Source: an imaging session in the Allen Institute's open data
# Superficial interneurons agree on a favourite picture, and deep ones do not

In one narrow column of a mouse's primary visual cortex, nearly every inhibitory neuron distinguished among eight photographs. Near the surface, the cells largely agreed. Almost two thirds were most active for the same picture, and their mean signal nearly doubled while it was being shown. About 200 µm further down, the cells were just as selective but divided among the pictures, so their average barely moved.

The picture that the surface favoured was also the one whose arrival drove the column most weakly, and with the longest delay. Across the eight pictures, lasting activity in superficial interneurons ran opposite to the early response to a new picture, which was clearest in the cells beneath them.

## The circuit and the experiment

Cortical inhibition comes from several families of cells. Parvalbumin cells restrain the cell bodies of excitatory neurons, and somatostatin cells restrain their dendrites. VIP cells mainly inhibit other interneurons, especially somatostatin cells. Lamp5 cells supply much of the inhibition in layer 1. VIP and Lamp5 cells are commonest near the surface, and the other two families become more prominent with depth.

In this six-month-old female mouse, the calcium indicator jGCaMP8s was targeted to all inhibitory neurons, so any family named below is an inference. Eight stacked planes, each 400 µm wide, were imaged about 9.5 times a second for an hour. They held 765 cell bodies:

- 376 upper cells at 42–151 µm, roughly layer 1 and the top of layer 2/3.
- 214 middle cells at 214–257 µm.
- 175 deep cells at 294–338 µm, probably near the border with layer 4.

The mouse was in the first training stage that uses natural pictures. One picture flashed for a quarter of a second, followed by half a second of grey, over and over. Licking when the picture changed earned water. The mouse caught 77 of 95 changes, leaving aside five rewarded for free. It was also impulsive, licking at 37% of unchanged flashes that followed a pause of three seconds or more. Early licks postpone the change, so there were only 100 changes in 4,799 flashes. A typical block of one picture lasted 25 seconds, long enough for the circuit to settle.

Activity is given as ΔF/F, the percentage rise in a cell's fluorescence above its baseline. "Sustained activity" is the average over flash and grey together, from the fifth flash of a block onward. Pictures are numbered by how strongly they sustained the upper cells.

## Agreement among interneurons fades with depth

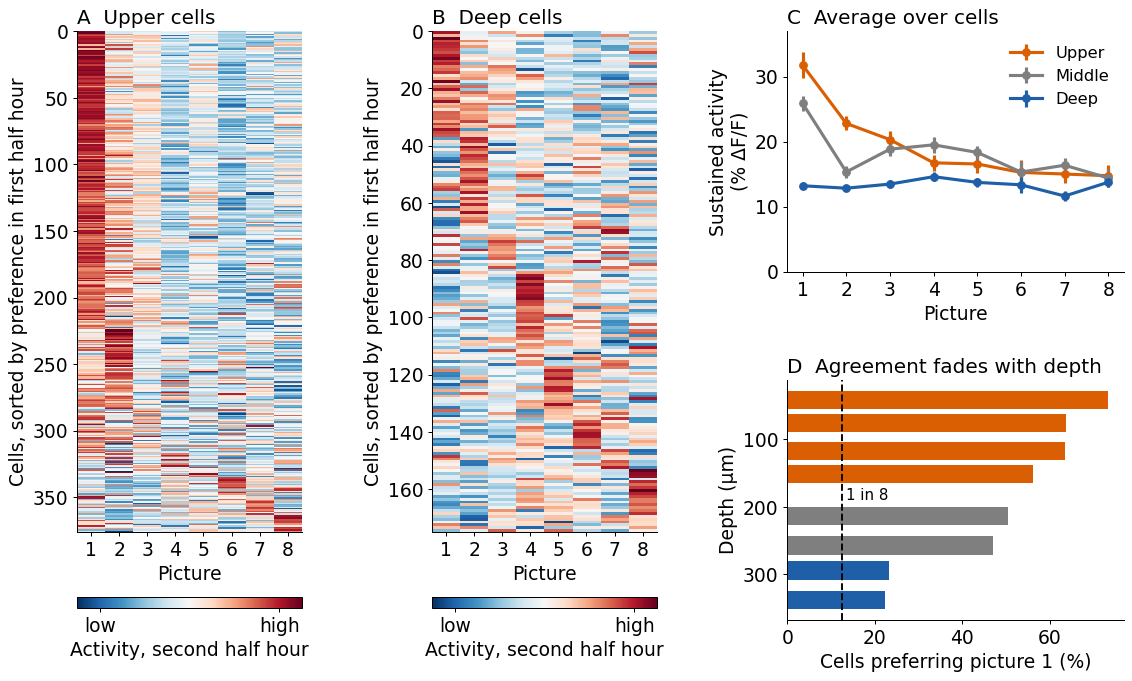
In panels A and B, each row is a cell, ordered by its preference in the first half hour and coloured by its activity in the second. Picture 1 was the favourite of 64% of upper cells, 49% of middle cells and 23% of deep cells. It held the upper population at 32% ΔF/F, against 17% for the other pictures on average, after allowing for running and licking. The deep population stayed between 12% and 15% for all eight, a spread no larger than chance. The favourite showed in the sustained level: judged only by the rise at each flash, about a fifth of upper cells preferred it.

The deep cells were far from indifferent. In each depth band, 94% of cells distinguished the pictures, and picture identity explained about 44% of a typical cell's variation from block to block. What changed was agreement. The preferences of two upper cells correlated at 0.35 on average, and those of two deep cells at 0.02. Superficial preferences added up, while deep preferences cancelled.

The bias recurred throughout the hour. With running and licking allowed for, eleven of picture 1's twelve blocks were among the 19 most active of all 101. Running did not create it: 67% of upper cells preferred picture 1 when the mouse stood still. Running actually diluted it, to 39%.

One observation complicates the contrast. The neuropil, the mesh of labelled axons and dendrites between cell bodies, favoured picture 1 at every depth. Without subtracting its glow, 37% of deep cells did too. But the brightest cells, which that glow affects least, showed the full gradient with no subtraction: 65% above and 23% below. The deep layer may receive picture-biased inhibition even though its own interneurons average out, or the glow may be stray light from above.

Interneurons draw much of their excitation from nearby excitatory cells, so a shared preference may reflect a bias in that pool. Individual preferences can arise from selective wiring: parvalbumin cells are most strongly coupled to excitatory cells with similar responses (Znamenskiy and colleagues, 2024, Neuron). The whole column views one small part of the screen, so a neighbouring column might well favour another picture.

## The favourite picture arrives weakly and late

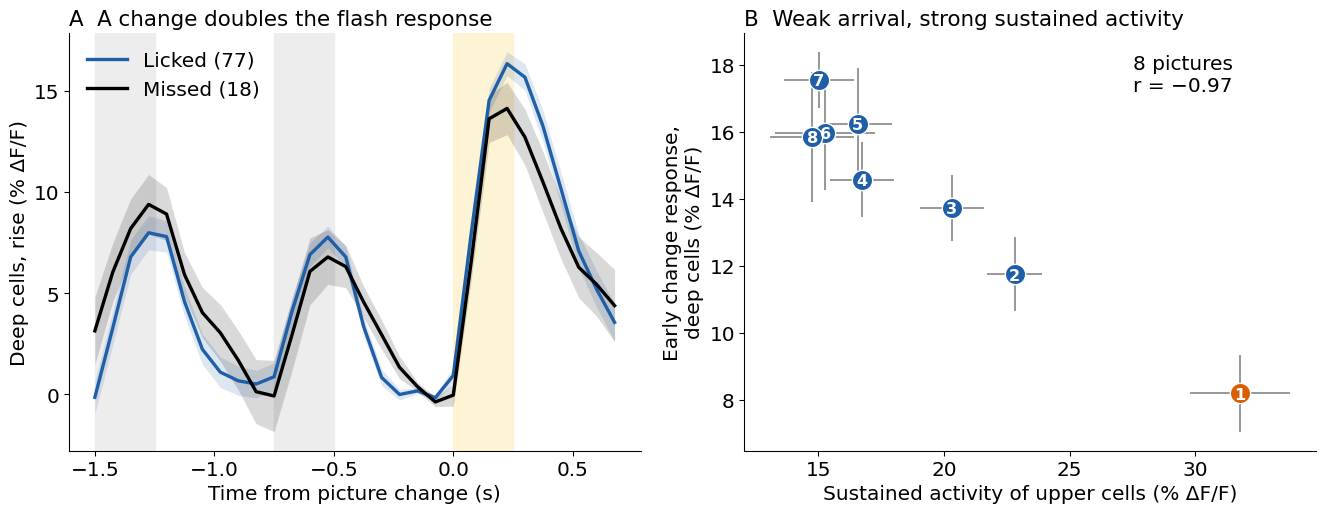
As expected in this task, a change enlarged the flash response (panel A, new picture in yellow). Between 75 and 180 ms after onset, the population responded 2.4 times as strongly to a new picture as to the same picture repeated. The enhancement was reliable in 386 cells, and only two showed the reverse.

This early response was mainly sensory. Deep cells rose by 14.2% when the mouse went on to lick and by 14.0% on its 18 misses, and caught changes pulled slightly ahead only afterwards. Upper cells showed a marginal advantage for caught changes, 9.2% against 7.3%. False alarms brought almost no enhancement. A new picture probably gains its advantage by recruiting rested synapses, as modelled for this task by Hu and colleagues (2021, PLoS Computational Biology).

The surprise lies in how the pictures differed (panel B). A change to picture 1 raised the deep cells by only 8%, against 15% for the others. It also arrived weakly in middle cells, 11% against 17%, and even in the upper cells that went on to favour it, 7% against 10%. Across all eight pictures, the smaller the early deep response, the higher the upper cells' sustained activity. The correlation was −0.97, and it stayed strong without picture 1. It appeared in both halves of the session, although in the first it leaned heavily on that picture.

Picture 1 was also slow. Its repeated flashes began to lift middle and deep cells about 25 ms later than those of the other pictures. They brought the cells halfway to their peak in 90 ms, against roughly 60–80 ms. Part of its weak early response is therefore delay. About 100 ms later in the response, the correlation across pictures had softened to −0.61. For the size of responses to repeated flashes it was only −0.28. Eight pictures are few, and this relation was noticed rather than predicted.

A weak, late response is what low contrast produces in visual cortex. Other work shows that VIP cells prefer low contrast and somatostatin cells prefer high contrast. Layer 2/3 also holds more excitatory cells that prefer low contrast than deeper layers do (Millman and colleagues, 2020, eLife). My guess is that picture 1 put a faint region in front of this column. Weak input would recruit little somatostatin inhibition and leave the superficial network free to stay active. Against this, the deep cells as a whole were no quieter under picture 1 once it had settled in. The pictures were not available to check the idea. Pupil size was not available either, so a picture-linked change in arousal remains possible.

## The old picture's calcium trace lingers longest near the surface

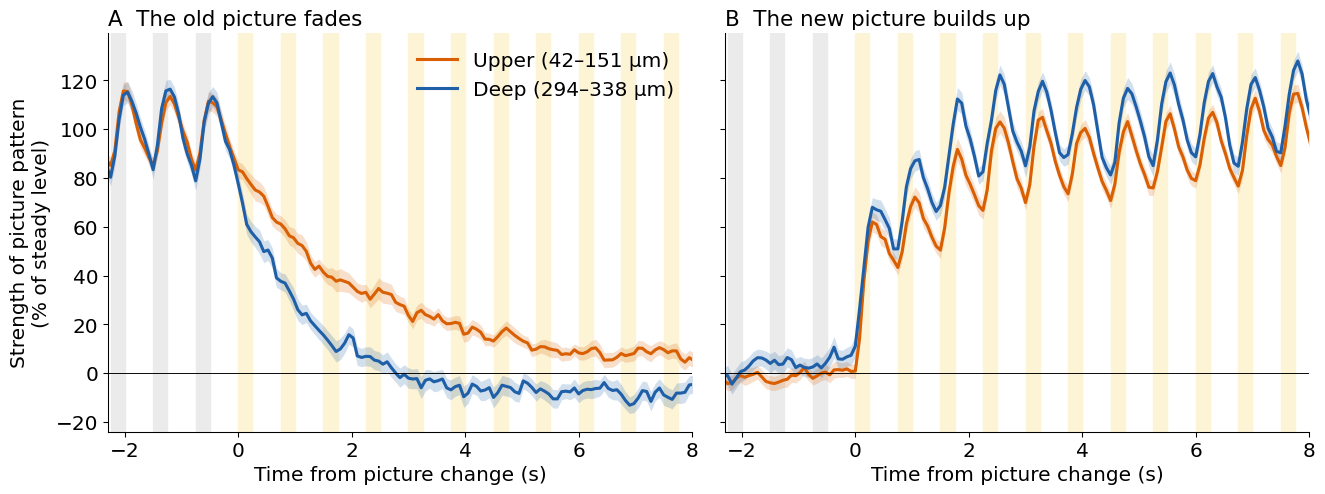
Each picture set up its own pattern of more active and less active cells. That pattern dipped by only about a quarter during each grey gap. Activity late in the gap identified the picture 98% of the time, using patterns learned from the other half of the session. Chance is one in eight.

After a change, the old pattern fell to half strength in 0.5 seconds among deep cells and in 1.2 seconds among upper cells. Three seconds on, the deep cells had lost it, while the upper cells kept a quarter of it. The new pattern reached about half strength on its first flash and was nearly complete by the third or fourth. It then held without fading through 45 seconds of repetition.

This resembles a memory of the last picture, which the task requires, but calcium offers a duller explanation. Calcium and its indicator outlast the spikes that produce them, and more indicator slows the decay. Indeed, bright upper cells took 1.6 seconds to halve and dim ones 0.9 seconds. In firing estimated from the calcium signal, the old pattern all but vanished within a second at every depth, and the new one was complete on its first flash.

Brightness does not explain the depth difference, because bright deep cells took only 0.6 seconds. Interneuron families may clear calcium at different rates, or superficial cells may really fire for longer, which such estimates could miss. The session shows a slower calcium signal near the surface and cannot establish persistent firing.

## Preferences hold for the hour

A selective cell's profile over the eight pictures correlated at a median of 0.87 between the first and second half hours. Random halves of the blocks gave the same value, so separation in time cost almost nothing. The top picture stayed the same in 68% of cells, against 69% for random halves. This stability did not rest on the shared favourite, since without picture 1 the correlation was still 0.82.

The population did drift a little. Patterns from two blocks of the same picture correlated at 0.48 when less than five minutes apart, and at 0.36 when more than half an hour apart. The response to changes stayed near 12% ΔF/F in each third of the session. Although the mouse was still in training, the hour brought little sign of retuning. Preferences this steady probably come from established connections.

## Running lifts most cells and strengthens a ramp before each flash

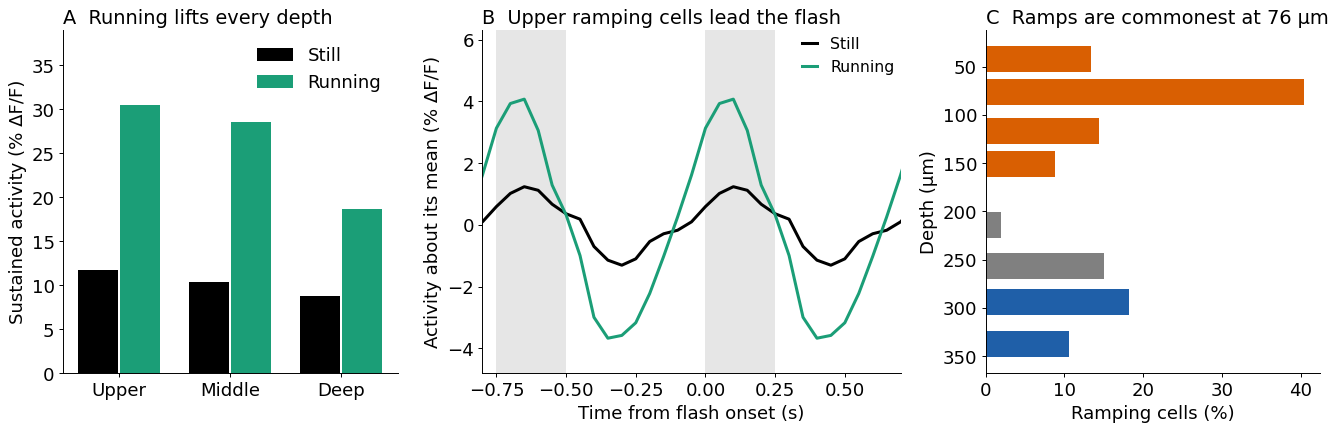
The mouse ran about a third of the time. With the picture taken into account, running raised activity in 85% of cells and lowered it in 5%. Upper cells went from 12% to 31% ΔF/F, and deep cells from 9% to 19%. The flash response riding on that level grew modestly in deep cells, from 7.2% to 8.3%, and proportionally more in upper cells, from about 2% to 4%. Broad recruitment of interneurons by running is well known (Pakan and colleagues, 2016, eLife).

Running and picture 1 each lifted the upper population by a similar amount, and more than four in five upper cells rose with both. Cells lifted more by one tended loosely to be lifted more by the other (rank correlation 0.35). The two influences converge on the same cells, but whether they arrive by separate routes is unknown.

About 120 cells, 16% of the total, began climbing during the grey gap before the next picture appeared. They made up 40% of the cells at 76 µm, only 2% at 214 µm, and 9–18% at the other depths. Their ramp was about 5% ΔF/F during running and under 2% at rest, measured in blocks not used to pick the cells. The mouse's speed itself rose and fell with the flashes, but the ramp persisted for the pictures that produced the least of this rhythm.

The 74 upper ramping cells peaked about a tenth of a second into the flash and fell while it was still on (panel B, one average cycle drawn twice). The 45 further down were mostly excited by the flash. They were also unusually sensitive to licking, so tissue movement may contribute to their ramp.

The upper group's depth, timing and sensitivity to running suggest VIP cells, although Lamp5 cells share those depths. In well-trained mice, VIP cells ramp between familiar pictures and are suppressed by their onset, whereas novel pictures excite them (Garrett and colleagues, 2020, eLife). Here a similar pattern was already present in the first picture stage of training, though the number of earlier days in that stage is unknown. The ramp need not be a prediction. Recovery from inhibition after each flash, under a steady drive from running, would look the same.

Upper ramping cells preferred picture 1 about as often as other upper cells did, 68% against 63%. The shared favourite therefore extends well beyond this possible VIP group.

## Almost every cell keeps time with the flashes

Flashes excited 608 cells and suppressed 25. The typical flash response was 2% ΔF/F in upper cells and 8% in deep cells, which lie closer to the main input from the thalamus. The remaining 132 cells were on average no more or less active during a flash than just before it, and three quarters of them were upper cells.

These cells did not ignore the flashes. More than four in five rose and fell with the flash cycle, typically by about 4% ΔF/F. Most peaked near the moment the picture appeared, so that their rise before it and their fall after it cancelled. About two fifths were ramping cells, and the same alternation of inhibition and recovery may shape the others. In addition, 116 of the 132 changed their sustained activity with the picture.

In all, 98% of the column's interneurons followed the flash rhythm, whether through vision or through the movements it paced. Only a handful showed neither that rhythm nor a picture preference, although completely silent cells could have escaped detection.

## One slow fluctuation spans the column

After pictures, running, licking and reward were accounted for, the cells still rose and fell together. One common signal carried 20% of the remaining variance, against under 1% when the cells' records were shifted in time relative to each other. It moved 95% of cells in the same direction and varied over a few seconds.

The correlation between two cells averaged 0.16 and depended little on horizontal distance: 0.18 within 50 µm and 0.14 beyond 300 µm. It was at least as strong among the brightest cells, which argues against shared background glow. Cells with similar picture preferences were more tightly linked than cells with opposed ones, 0.23 against 0.10. The common signal may reflect arousal, which modulates interneurons in a graded way according to molecular type (Bugeon and colleagues, 2022, Nature). Shared visual input would add the extra coupling between like-tuned cells.

The population's two lowest stretches came when the mouse stopped and touched the spout repeatedly, for about 30 and 55 seconds, without reward. Mean activity sank to −1% and 2% ΔF/F, from about 9% in other still periods with the same pictures. Flash responses continued. The mouse may have been grooming, but two episodes cannot establish that.

Two tempting readings failed. Activity dipped before false alarms, as though falling inhibition released the lick. But the dip added nothing reliable to predicting a lick once recent licking, running and the picture were known.

Also, the three deepest planes seemed to contain two opposing teams of about 50–80 cells each, one brightening and one dimming as the mouse licked. Their difference followed individual licks and was largest in cells with blurred outlines. That is what happens when tissue moves through the focal plane, so these teams are probably mechanical. Allowing for that movement left the picture preferences and the common fluctuation essentially unchanged.

## What the column suggests

This is one column in one mouse, seen through calcium, with no excitatory cells recorded. Within those limits, its interneurons changed character over 300 µm. Deep cells marked each flash sharply, doubled their response to a change, and spread the pictures among themselves at a nearly constant total. Upper cells followed flashes weakly and held a slow, shared level set by both the picture and the animal's movement.

More interneuron activity need not mean more inhibition of excitatory cells, because many superficial interneurons inhibit other interneurons. If the low-contrast guess is right, the upper circuit may be raising cortical sensitivity where the image is faint. That guess makes a testable prediction: the shared favourite should change from column to column, following whichever picture is locally weakest.

